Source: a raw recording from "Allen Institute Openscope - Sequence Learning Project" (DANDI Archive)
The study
Head-fixed mice on a running wheel passively watch three 2 s greyscale natural movie clips (A, B, C) while two-photon imaging covers four visual cortical areas at two depths each. It asks whether cortical neurons come to predict a learned sequence, and whether this is common to several areas.

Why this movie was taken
One of many recordings; this excerpt was not chosen for what it shows. Awake male mouse 686381, 119 days old (Cux2-CreERT2;Camk2a-tTA;Ai93), about 50 min into a training session with no earlier one on record. Area PM, 183 µm deep. GCaMP6f in upper-layer excitatory neurons brightens when a cell fires. Left: fluorescence. Right: dF/F against each pixel's median in this clip, 0% black to +36% white, smoothed more. Flickering speckle is noise. 142 frames over 59.32 s, about 0.42 s apart, each averaging 4 raw frames; 1.21 µm per pixel. Motion-corrected by the authors; no bleaching correction. After 500 A-B-C repeats, random order begins at 0.7 s, so almost no fixed sequence is included. Grey screen from 4.8, 12.8 (4 s), 44.8 and 52.8 s (4 s). Running is mainly at 15-18 s (10 cm/s) and 51-54 s (23 cm/s), with slower movement at 27-30 s.

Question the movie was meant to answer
Which cells in this field change brightness, when, and is there any relation to the clips, grey screens or running?

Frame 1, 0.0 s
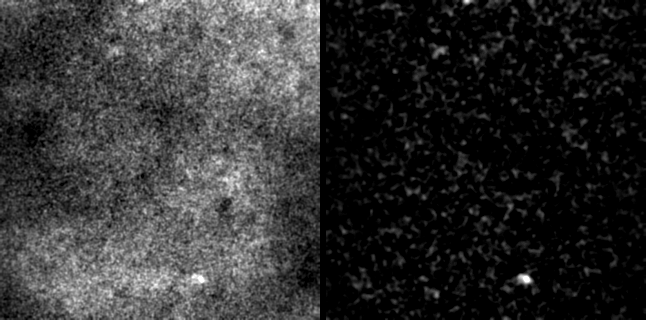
These are layer 2/3 excitatory neurons of area PM, a higher visual area that receives input from primary visual cortex and exchanges signals with other cortical areas. Each spike opens voltage-gated calcium channels, and GCaMP6f binds the incoming calcium and brightens. Because that signal decays over hundreds of milliseconds, a frame reports recent bursts rather than single spikes. In other recordings, upper-layer cells fire sparsely, and both visual input and arousal or running alter their activity. After 500 A-B-C repeats, the clip order is about to become random, so the population can be tested for responses to clips, grey screens and running, though one minute with little fixed sequence says little about learned prediction.

At this moment most of the network is quiet. One compact, soma-sized source is strongly active, bright in raw fluorescence and well above its own median in dF/F, so it has probably just fired a burst. A second source, cut by the field's edge, and a fainter patch in the same half of the field are also raised. The diffuse glow between cells is probably mostly neuropil, with darker zones likely shadowed by overlying vessels. The close-up region holds only noise-like speckle, with no convincing active soma. One frame cannot link the active cell to a clip.

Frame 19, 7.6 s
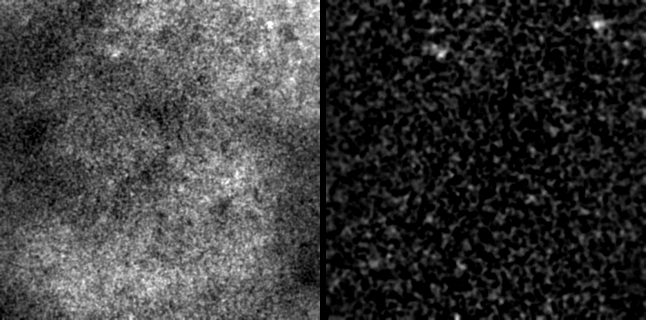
Activity passes between scattered layer 2/3 neurons, with no whole-population response, as expected of sparse upper-layer firing. The cell active at the start is silent by 0.4 s. A neighbour about 40 µm away then saturates dF/F at 0.8 s, the strongest event so far. Its calcium is cleared by about 2 s, and it rises again, more weakly, at 2.5–2.9 s. Both rises fall as a presentation of clip C ends (at 0.7 and 2.8 s), so late content of that clip may drive it. Another source appears at 3.4 s, 0.6 s into clip A. A cell elsewhere is weakly up at 3.8 s, brightest at 5.0 s and gone by 6.3 s; its rise begins during clip A, so the grey screen at 4.8 s cannot have started it. One weak source appears late in the grey, at 6.3 s.

Clip C returns at 6.8 s. A source near the field's corner, up at 1.3 s shortly after the previous C onset, is up again at 7.1 s. Now the faint patch seen during C at the start is raised again, with a new source elsewhere. These repeats make a response to clip C possible, though two or three events are not proof. Diffuse signal jumps for one frame at 2.9 s, just after clip A begins, which shared neuropil input or stray screen light could cause. The mouse is not running.

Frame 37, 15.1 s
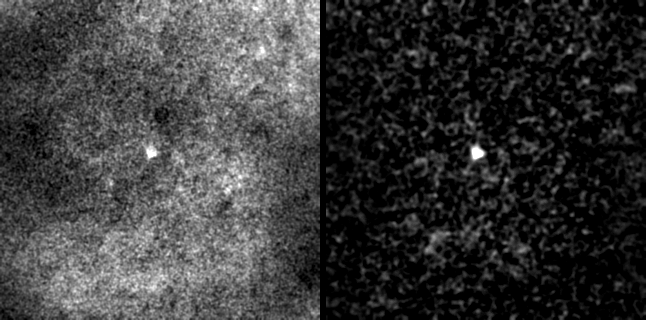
Layer 2/3 firing stays sparse, but some cells return. At 8.8 s the neuron that burst at 0.8 s saturates again, having started to rise at 8.4 s, and it falls over about a second as calcium is cleared. Clip C ends at 8.8 s, so this is its third rise around the end of that clip. During clip A, weaker sources follow at 9.7 s: the position seen at 3.4 s, again within 1 s of an A onset, and a nearby cell that stays weakly up to 10.5 s. At 10.9 s, as a second A begins, another neuron is bright for one frame and a source at the field's edge is up.

The grey screen starts at 12.8 s. One neuron is up at 13.0 s, and a second, weak source appears and returns intermittently through the grey, but there is no broad response. A central neuron then starts rising at 14.3 s, saturates by 14.7 s and is still very bright now. It began before the main run, though slight movement may precede it, so grey, arousal and spontaneous firing all remain possible. Diffuse signal jumps for one frame at 10.9 s, as it did at the A onset near 2.9 s, so it seems to follow the clips more than the mouse's movement.

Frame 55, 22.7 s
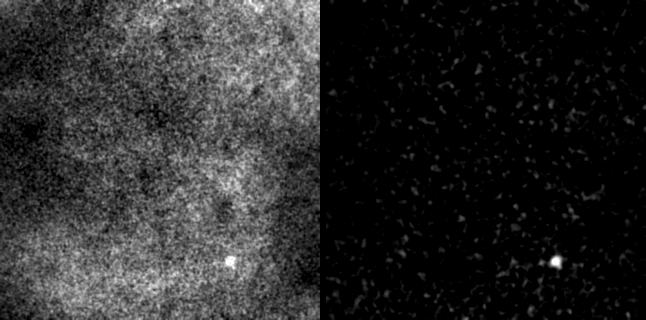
The most co-active moment so far comes as clip C returns at 16.8 s while the mouse runs. The central neuron from 15.1 s rises again at 16.8 s with three other sources. By 17.7 s two more layer 2/3 neurons are very bright, one with a curved signal beside it that could be a process or a neighbouring cell, and weaker sources are up elsewhere. The bright one without the curved signal is the recurring patch of 0.0 and 7.6 s, again during C.

Other cells also repeat with the clips. The corner cell of 1.3 and 7.1 s is bright at 17.2 s and again at 21.0 s, within 0.6 s of every C onset so far. A central cell is bright at 21.0 s, as clip B gives way to C. The neuron that burst at 0.8 and 8.8 s is clearly up at 18.5 s, fades by about 19.3 s, and is strongly active now, each time near the end of C, with running at 18.5 s over or nearly so and none now. Its firing therefore follows late C, not locomotion. Running may still have added to the gathering at 17.7 s, which no earlier C showed. Diffuse signal rises for a frame or more at 19.3 and 21.0 s, just after clip changes.

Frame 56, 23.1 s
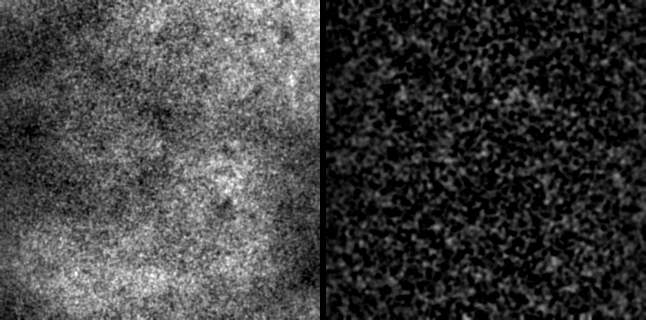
The neuron that was strongly active at 22.7 s keeps only about a third of its signal one 0.42 s frame later, leaving a faint patch at its position. No other soma has clearly taken over. GCaMP6f can fall this fast after a short burst, as calcium is pumped out and the indicator releases it, so the cell probably stopped firing as clip C ended at 22.8 s. The raised signal around it also makes the remnant harder to see.

Over the same step the diffuse signal rises across almost the whole field, without outlining individual cells. Clip B has just begun, and a similar rise at 19.3 s followed the previous B onset at 18.8 s. Synchronous visual input to axons and dendrites in the neuropil could do this; so could stray light from the screen, which would also brighten the whole field. The tissue pattern is no more different between these two frames than between other neighbouring frames, so movement of the focal plane is not needed to explain it. This is not evidence that many cell bodies fired.

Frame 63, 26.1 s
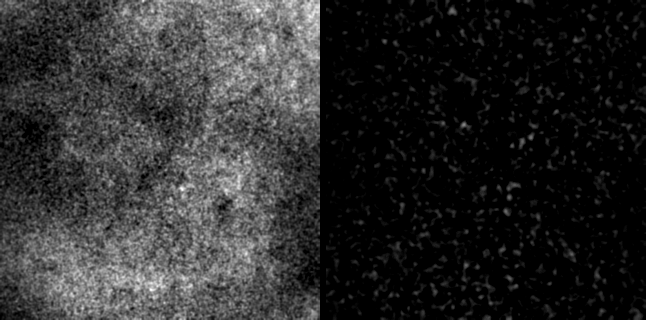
Scattered layer 2/3 neurons keep firing one after another during clip B and into clip C, with the main run over. A weak, broad source at 23.6 s, 0.7 s into B, is in the place where one appeared at 19.7 s in the previous B. At 24.0 s another soma-sized source is clearly up in raw fluorescence and dF/F, and it is back near baseline by 24.4 s. A central neuron then rises from 24.4 s, saturates dF/F at 24.8 s and is already fading at 25.2 s, gone by 25.7 s. Its rise precedes the change to clip C at 24.8 s, so C cannot have started it. The same cell was bright at 21.0 s, as the previous B ended, so late content of B is a plausible drive.

The corner cell is up at 25.2 s, 0.4 s into C, as it was after each earlier C onset; this repeatability favours visual drive. Now no soma is convincingly active. Diffuse signal rises early in B, as at 19.3 s, and falls late in C, as near 22.5 s, so it follows the clips and not the slower movement that is still to come.

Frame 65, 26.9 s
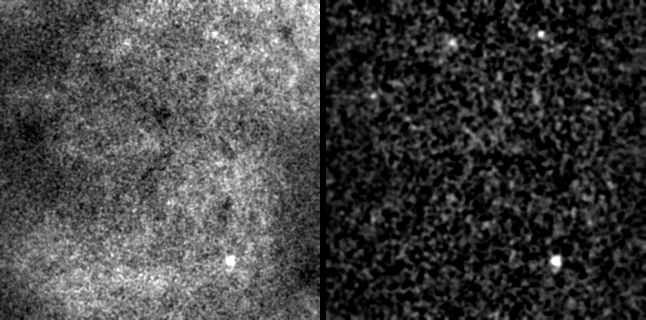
A recurring layer 2/3 neuron goes from near silence to a strong burst. It is not visible at 26.1 s, weakly up at 26.5 s and now very bright in raw fluorescence and dF/F, so calcium probably built up over several spikes. This is the cell that burst at 0.8, 8.8 and 22.7 s, and it has now risen around the end of all six C presentations seen, counting the weaker rises at 2.5 and 18.5 s. Clip C ends at 26.8 s, so the rise began before clip A and before the slower movement from 27 s. Late content of C is the most likely drive, with visual delay and the indicator's rise carrying the peak slightly past the clip's end.

Three smaller sources, well separated from it, are up only now; they may be somata or bright processes. Diffuse signal rises across the field in the same frame, as it did in the frames just after clip A began at 2.8, 8.8 and 10.8 s. That points to shared neuropil input or stray screen light at the change of clip, and some of the weak sources could be lifted by it. It cannot explain the bright neuron, which was already rising while the background was low.

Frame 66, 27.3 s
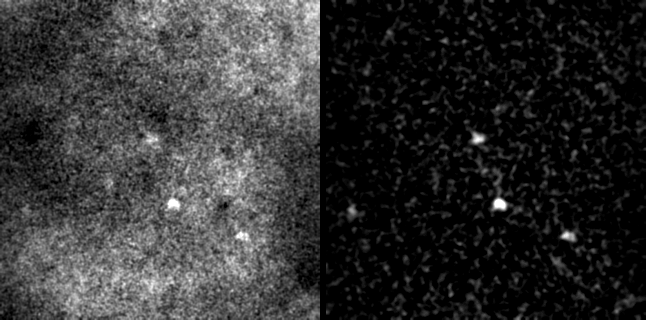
A different set of layer 2/3 neurons is now active, about 0.5 s after clip A began at 26.8 s. One near the middle of the field is very bright, and two others, each roughly 85–90 µm from it on opposite sides, are clearly up in raw fluorescence and dF/F. A fourth source, near the far edge, is weaker. None was obvious one frame earlier, so the three clear ones probably began firing within about 0.4 s. The brightest is in the position that was up at 3.4 and 9.7 s, each time within 1 s of an A onset, and one of its partners was weakly up at 9.7 s too. Shared tuning to early A content is therefore a better explanation than chance. A faint trail beside the brightest soma may be a dendrite but barely exceeds noise.

Slower movement also begins about now, and these responses are larger than in earlier A presentations, so arousal may add to the visual drive. The neuron that peaked at 26.9 s and the three weaker sources have gone, as expected when firing stops at the end of one clip and others start in the next. The tissue pattern changes no more than between other neighbouring frames, so a shift in focus is not needed.

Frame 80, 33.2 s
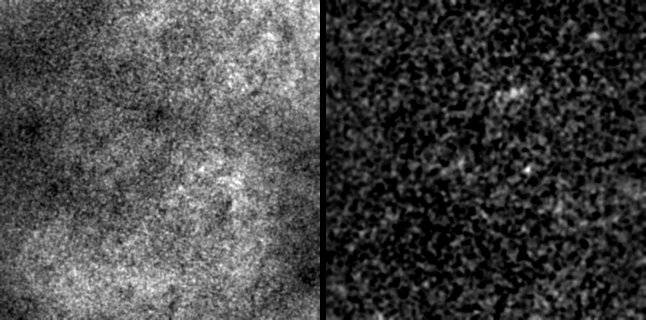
Layer 2/3 activity continues to follow the clips. Of the three neurons up at 27.3 s, one is lost by 27.7 s while the other two are both very bright; one stays strong to 28.6 s and is gone by 29.4 s, after clip A has ended. During clip B a weak ring-shaped source appears at 29.4–29.8 s, consistent with GCaMP6f largely excluded from a nucleus; it lies where a source was up at 24.0 s in the previous B. A broad patch at 29.4 s is where patches were raised at 19.7 and 23.6 s, also early in B. At 30.7 s the central cell of 21.0 and 24.8 s is bright for a frame, once more at the end of B.

Clip A returns at 30.8 s. A patchy source at 31.1 s lies where a cell was bright at 10.9 s, also just after an A onset. Then both neurons from 27.7 s rise at 31.5 s, one saturates dF/F at 31.9 s and it fades at 32.4 s. They therefore respond again to the same clip, with little reported running. B returns at 32.8 s, and the broad patch is up now, along with a small bright spot. Diffuse signal is high early in B at 29.4 and 33.2 s and low late in A, a visual pattern that needs no change of focus.

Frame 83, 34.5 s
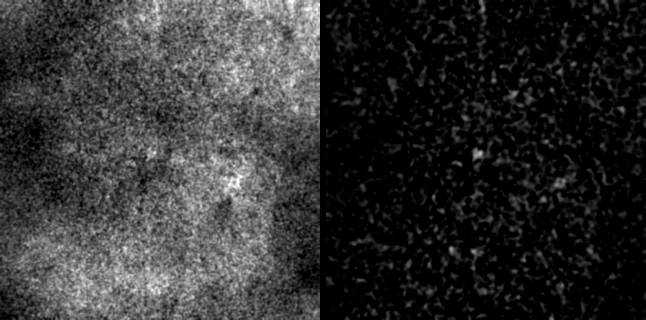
Weak, scattered layer 2/3 activity passes between cells during clip B, with no saturating burst like that at 31.9 s. The broad patch at 33.2 s becomes brighter and more compact at 33.7 s, 0.8 s into B, and is nearly gone at 34.1 s. It has now been raised early in each of four B presentations, so it is probably a neuron driven by early B content and not a chance event. A source near the field's edge is raised at 33.7 and 34.1 s, then disappears. Another, near the middle, appears at 34.1 s with a short tail that may be a dendrite and is fainter now; this is the cell that burst in the grey at 15.1 s, so its firing is not confined to grey. A weak ring-shaped source persists over the last two frames at a cell that is also bright in raw fluorescence.

The small spot at 33.2 s lasted little more than a frame. Diffuse signal peaks at 33.7 s and falls sharply by 34.5 s, repeating its course in earlier B presentations, so the fall is part of the response to the clip or of screen light and not a sign of movement. No grey screen or reported running coincides.

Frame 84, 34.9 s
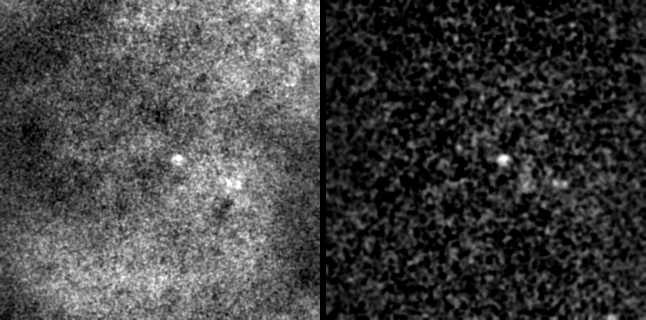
A layer 2/3 neuron near the middle of the field has gone from no detectable signal to the strongest source, compact and bright in both raw fluorescence and dF/F, so it probably fired a short burst within the last frame or so. It is the neuron that was bright at 21.0, 24.8 and 30.7 s. Each time clip B was ending or had just ended, and it has now done this for all four B presentations seen. Clip A began at 34.8 s, too recently to be the likely trigger; C followed two of the earlier B clips, so the cell's firing does not depend on which clip comes next. It probably reports late content of B.

It is not the nearby cell that was fading at 34.5 s: that one, a few tens of micrometres away, is now lost in the noise. The ring-shaped source persists for a third frame, now as two adjacent spots, perhaps opposite sides of the cytoplasm around a dim nucleus. A faint patch between it and the bright neuron is doubtful. Diffuse signal jumps across the field, as it did just after earlier A onsets, so the rise goes with the clip change and is not evidence of movement. No reported running coincides.

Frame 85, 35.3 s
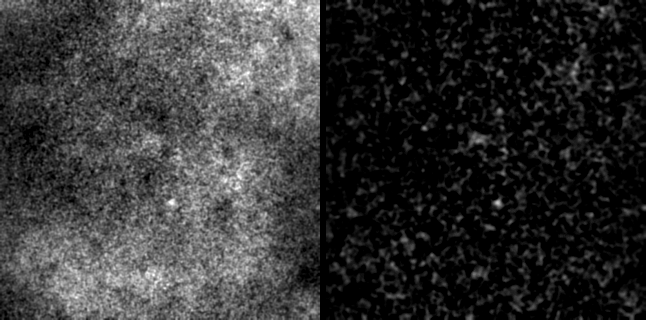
The layer 2/3 neuron that was brightest at 34.9 s has lost its signal within one frame, and a weaker cell roughly 50 µm away is now the clearest active source. It is compact and visible in both raw fluorescence and dF/F, so it probably fired a modest burst. This is the cell that was very bright at 27.3–27.7 s and up at 31.5 s, and it is again about 0.5 s into clip A. A broader, fainter patch on the other side of the silenced neuron is also raised; it lies where a third cell was clearly up at 27.3 s, 0.5 s into A. The same small group thus reappears at the same phase of the same clip, which supports a visual response, although the responses are weaker than at 27.3 s, when the mouse was moving slowly.

The paired spots of the ring-shaped cell have faded into noise in dF/F, though its raw fluorescence remains patchily bright. Calcium clearance after a short burst can account for the first neuron's loss. Diffuse signal drops across the field at this point of clip A, as it did after earlier A onsets, so no shift of focus has to be assumed. No reported running coincides.

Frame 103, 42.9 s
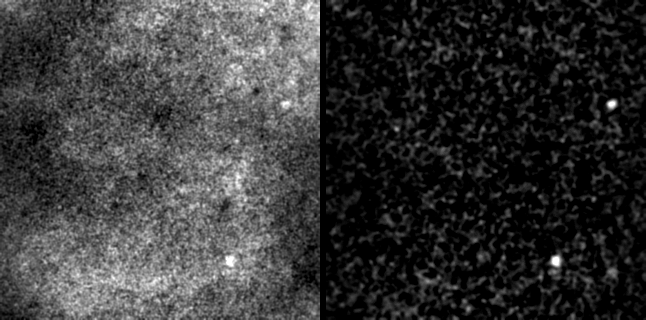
Clip-related bursts continue among otherwise quiet layer 2/3 neurons. The cell raised at 35.3 s is fading when the other strong clip A neuron rises at 35.7 s, 0.9 s into A. With A repeated at 36.8 s, a new cell about 40 µm from it saturates dF/F at 37.0 s, and the A neuron returns at 37.4 s and saturates at 37.9 s, 1 s into the clip, fading by 38.2 s. It has now been clearly active in five A presentations, but it stays silent when A is repeated once more at 38.8 s, so the response is selective without being certain. Another cell is bright for a frame at 38.7 s.

No soma is convincing at 40.4 s. Clip C begins at 40.8 s; the corner cell is weakly up at 41.2 s and the patch of 7.6 and 17.7 s is up at 41.7 s, both at their usual phase of C. Now two well-separated neurons are clearly active. One is the late-C neuron of 0.8 and 26.9 s, 35 µm from the 37.9 s cell, bright as C ends at 42.8 s. The other, the cell of 5.0 s, was already up at 42.4 s, so the new clip cannot have started either with confidence. No running or grey onset coincides, and diffuse signal again falls late in clips.

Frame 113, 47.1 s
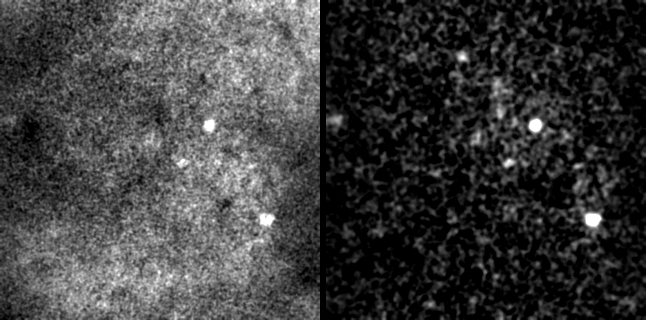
Layer 2/3 activity shifts from single clip-driven bursts to several neurons active together, without reported running. The pair active at 42.9 s falls silent as the corner cell saturates at 43.3 s, 0.5 s into a second clip C. The late-C neuron then saturates dF/F at 44.5 s, 1.7 s into this C, and stays bright at 45.0 s; because it rose before grey onset at 44.8 s, the grey did not start it.

The grey recruits other cells. A weak source at 45.0–45.4 s is one that was weakly up through the grey from 13.0 s. At 45.9–46.3 s at least three neurons are active, two bright, and a fourth becomes compact. The brightest lies where weaker sources appeared at 6.3 and 14.7 s, each more than 1 s into a grey period, so it may respond to clip offset or sustained grey. Its companions were not seen in earlier greys.

Now, 0.3 s after clip A begins at 46.8 s, a different set has taken over: two very bright neurons, probably strongly bursting, and weaker sources with patchy haze, perhaps neuropil. One of the bright pair is where sources were up at 10.9 and 31.1 s, also just after A onsets, so early visual drive is plausible, though most A onsets did not recruit it.

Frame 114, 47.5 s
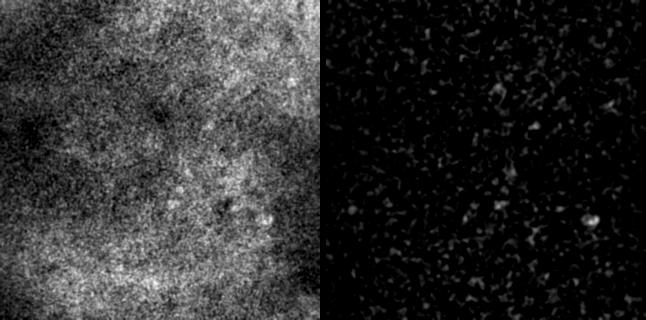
The two strongly bursting layer 2/3 neurons have probably stopped or nearly stopped firing, and their calcium is being cleared. Both saturated dF/F at 47.1 s; one now keeps a modest signal, about half its earlier rise, and the other only a faint trace at the same position. Those residues fit GCaMP6f decaying after a burst, though saturation of dF/F hides the full size of the fall in that view. The brighter remnant is uneven, with a crescent of signal in raw fluorescence, perhaps cytoplasm beside a dim nucleus.

The weaker sources and patchy haze have sunk into noise, and no other neuron clearly takes over. A faint patch is raised at the central cell that usually responds early in clip A; at 0.7 s into the clip this is its usual phase, but the response is weak. The onset response to A was therefore brief and did not spread to many cells. Diffuse signal also drops across the field, as it does at this point of other A presentations, so the drop accompanies the clip and is not evidence of movement. No reported running coincides.

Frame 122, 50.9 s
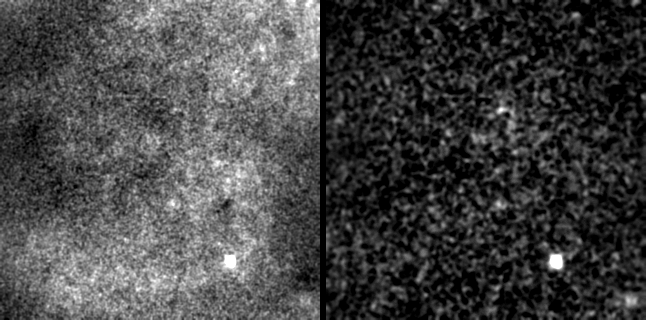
The late-C neuron builds to the strongest burst of this interval. It is undetectable at 49.6 s, compact and bright at 50.5 s, and now saturates dF/F and stands out in raw fluorescence, so calcium probably built up over repeated spikes. Clip C runs from 48.8 to 50.8 s, and the cell has now fired around the end of all nine C presentations seen. This rise precedes both the change to A and the main run from 51 s, so late C content is the likely cause and neither of those started it.

Earlier, the 47.5 s remnant fades by 48.3 s, while the edge cell of 5.0 and 42.9 s rises from 48.0 s, is bright at 48.3 s and fades by 48.8 s. Three separated neurons then appear at 49.2 s, 0.4 s into C. Two are the corner cell and the cell of 17.7 and 41.7 s, each at its usual early phase of C, and the latter stays bright at 49.6 s; the third is new at this phase.

Diffuse signal is higher at 49.2 s and now, soon after clip onsets, and low at 50.5 s, late in C. That recurring course may lift some of the weaker sources now visible, but it cannot explain the main burst.

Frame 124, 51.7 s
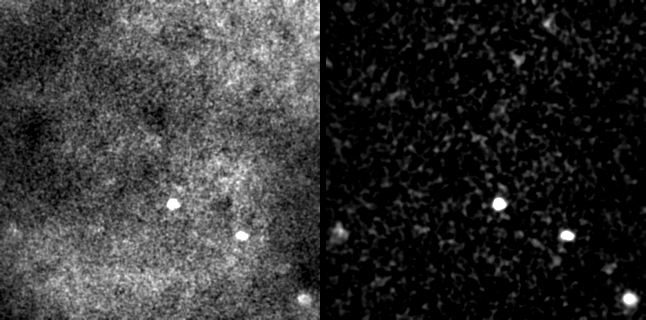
Clip A recruits its neurons again, now more strongly, as the main run begins. The late-C cell that saturated dF/F at 50.9 s keeps a modest signal at 51.3 s and only a trace now, as expected when firing stops and calcium is cleared. The central A neuron and one near the field's edge, both faint at 50.9 s, saturate by 51.3 s and stay bright. A third neuron becomes very bright only now; it is the later A cell of 28.2, 31.9 and 37.9 s. The order, central cell first and this cell after it, repeats that at 27.3–27.7 s. A ring-shaped source seen at 51.3 s and now gone lies at the third position active at 27.3 s, 0.5 s into A. A broad patch at the opposite edge is newly raised.

These cells are thus best explained by clip A. Each frame averages 0.4 s, so the faint signal at 50.9 s does not rule out an early response to the change at 50.8 s. Running may raise their gain: the edge cell and central cell are at their strongest so far, and in other work locomotion enlarges visual responses of layer 2/3 excitatory cells in V1 (PMC5030095). One run cannot separate that from ordinary variation.

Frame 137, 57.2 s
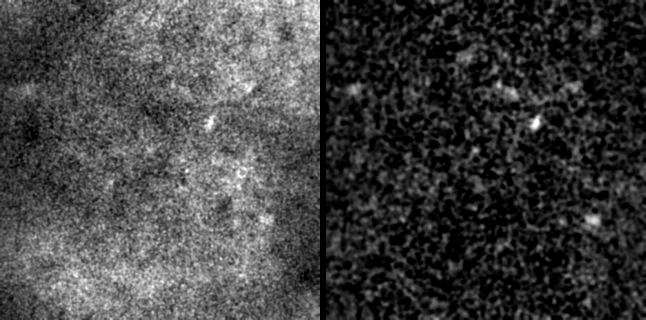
Layer 2/3 firing moves from the clip A cells to a different set in grey. By 52.6 s two of the three bursting cells have fallen silent or nearly so while running continues; the later A cell stays saturated until then but is gone by 53.4 s, after the grey starts at 52.8 s. A few sources near one edge are up at 52.2 s.

At 53.4 s three other neurons are active, with weaker sources elsewhere. One starts at 52.9 s, stays bright to 54.2 s and is weakly up until about 55.9 s. It was also weakly up in the greys from 13.0 and 45.0 s, so it is probably driven by clip offset or grey, with running perhaps enlarging this response. A central neuron is active from 55.1 to 56.4 s, after the main run. It is the cell that burst at 15.1 s, and in both 4 s grey periods it fires in the second half, which does not require running. A cell at the field's corner is up from 54.2 s and very bright at 55.5 s; it lies about 18 µm from the earlier edge cell, so it is probably a neighbour.

Now, about 0.4 s after clip B begins, the central cell is silent and an elongated source is brightest, with another toward the edge. These are the pair that burst at 47.1 s, when a clip also followed grey. Diffuse signal rises, as after earlier B onsets.

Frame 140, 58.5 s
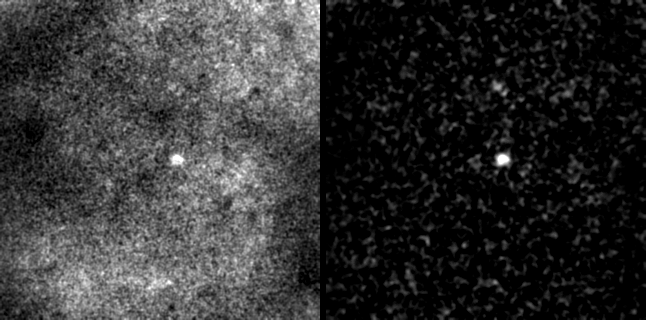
One central layer 2/3 neuron goes from near silence to a strong burst while the network around it stays quiet. It is barely above noise at 58.1 s, then saturates dF/F and stands out in raw fluorescence now, so it probably fired several spikes within about half a second. With clip B on since 56.8 s, the burst comes 1.3–1.7 s into it and before the change at 58.8 s. The same neuron was bright at 21.0, 24.8, 30.7 and 34.9 s, so it has now fired late in all five B presentations. Late B content is the likely drive; clip onset, the coming change and the finished main run are not.

The elongated source and its partner of 57.2 s have gone by 57.6 s, a brief response to clip onset. One nearby source persists in all four frames, strongest at 57.6–58.1 s and faint now, which suggests sustained weak firing early in the clip. Its fainter neighbour, clear only at 57.2–57.6 s, is in the place raised early in each earlier B. Diffuse signal falls as the central cell brightens, as it usually does late in B, so a general background rise cannot explain the burst.

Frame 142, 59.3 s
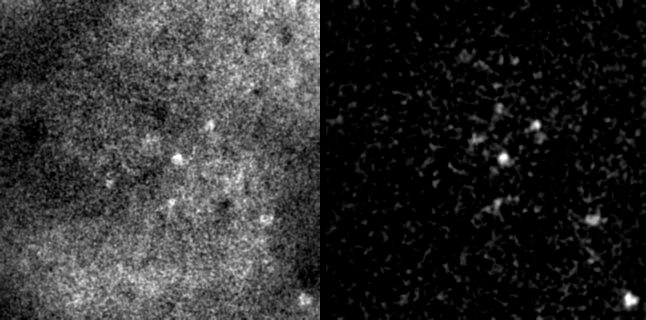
As clip B gives way to clip A at 58.8 s, layer 2/3 activity spreads from one strongly bursting neuron to several separated cells. The late-B neuron stays saturated in dF/F at 58.9 s, looking larger as calcium remains high, and is smaller and dimmer now, so its firing has probably slowed or stopped. A neighbour roughly 60 µm away is up at 58.9 s and stays up now, and a source farther toward the edge follows a similar course; these are the pair active just after clips began at 47.1 and 57.2 s. The cell at the field's corner becomes very bright only now, 0.5 s into A, as the same cell did at 51.3 s, and this time without running. A weak branched patch lies at the central A neuron, again at its usual phase.

Diffuse signal falls as these sources sharpen, so a general rise cannot explain them. Over the minute, activity stays sparse, but much of it is repeatable: separate neurons follow early C, late C, early A, early B, late B and grey. Running is not needed for most of this firing, though several cells gave their largest responses while the mouse ran.

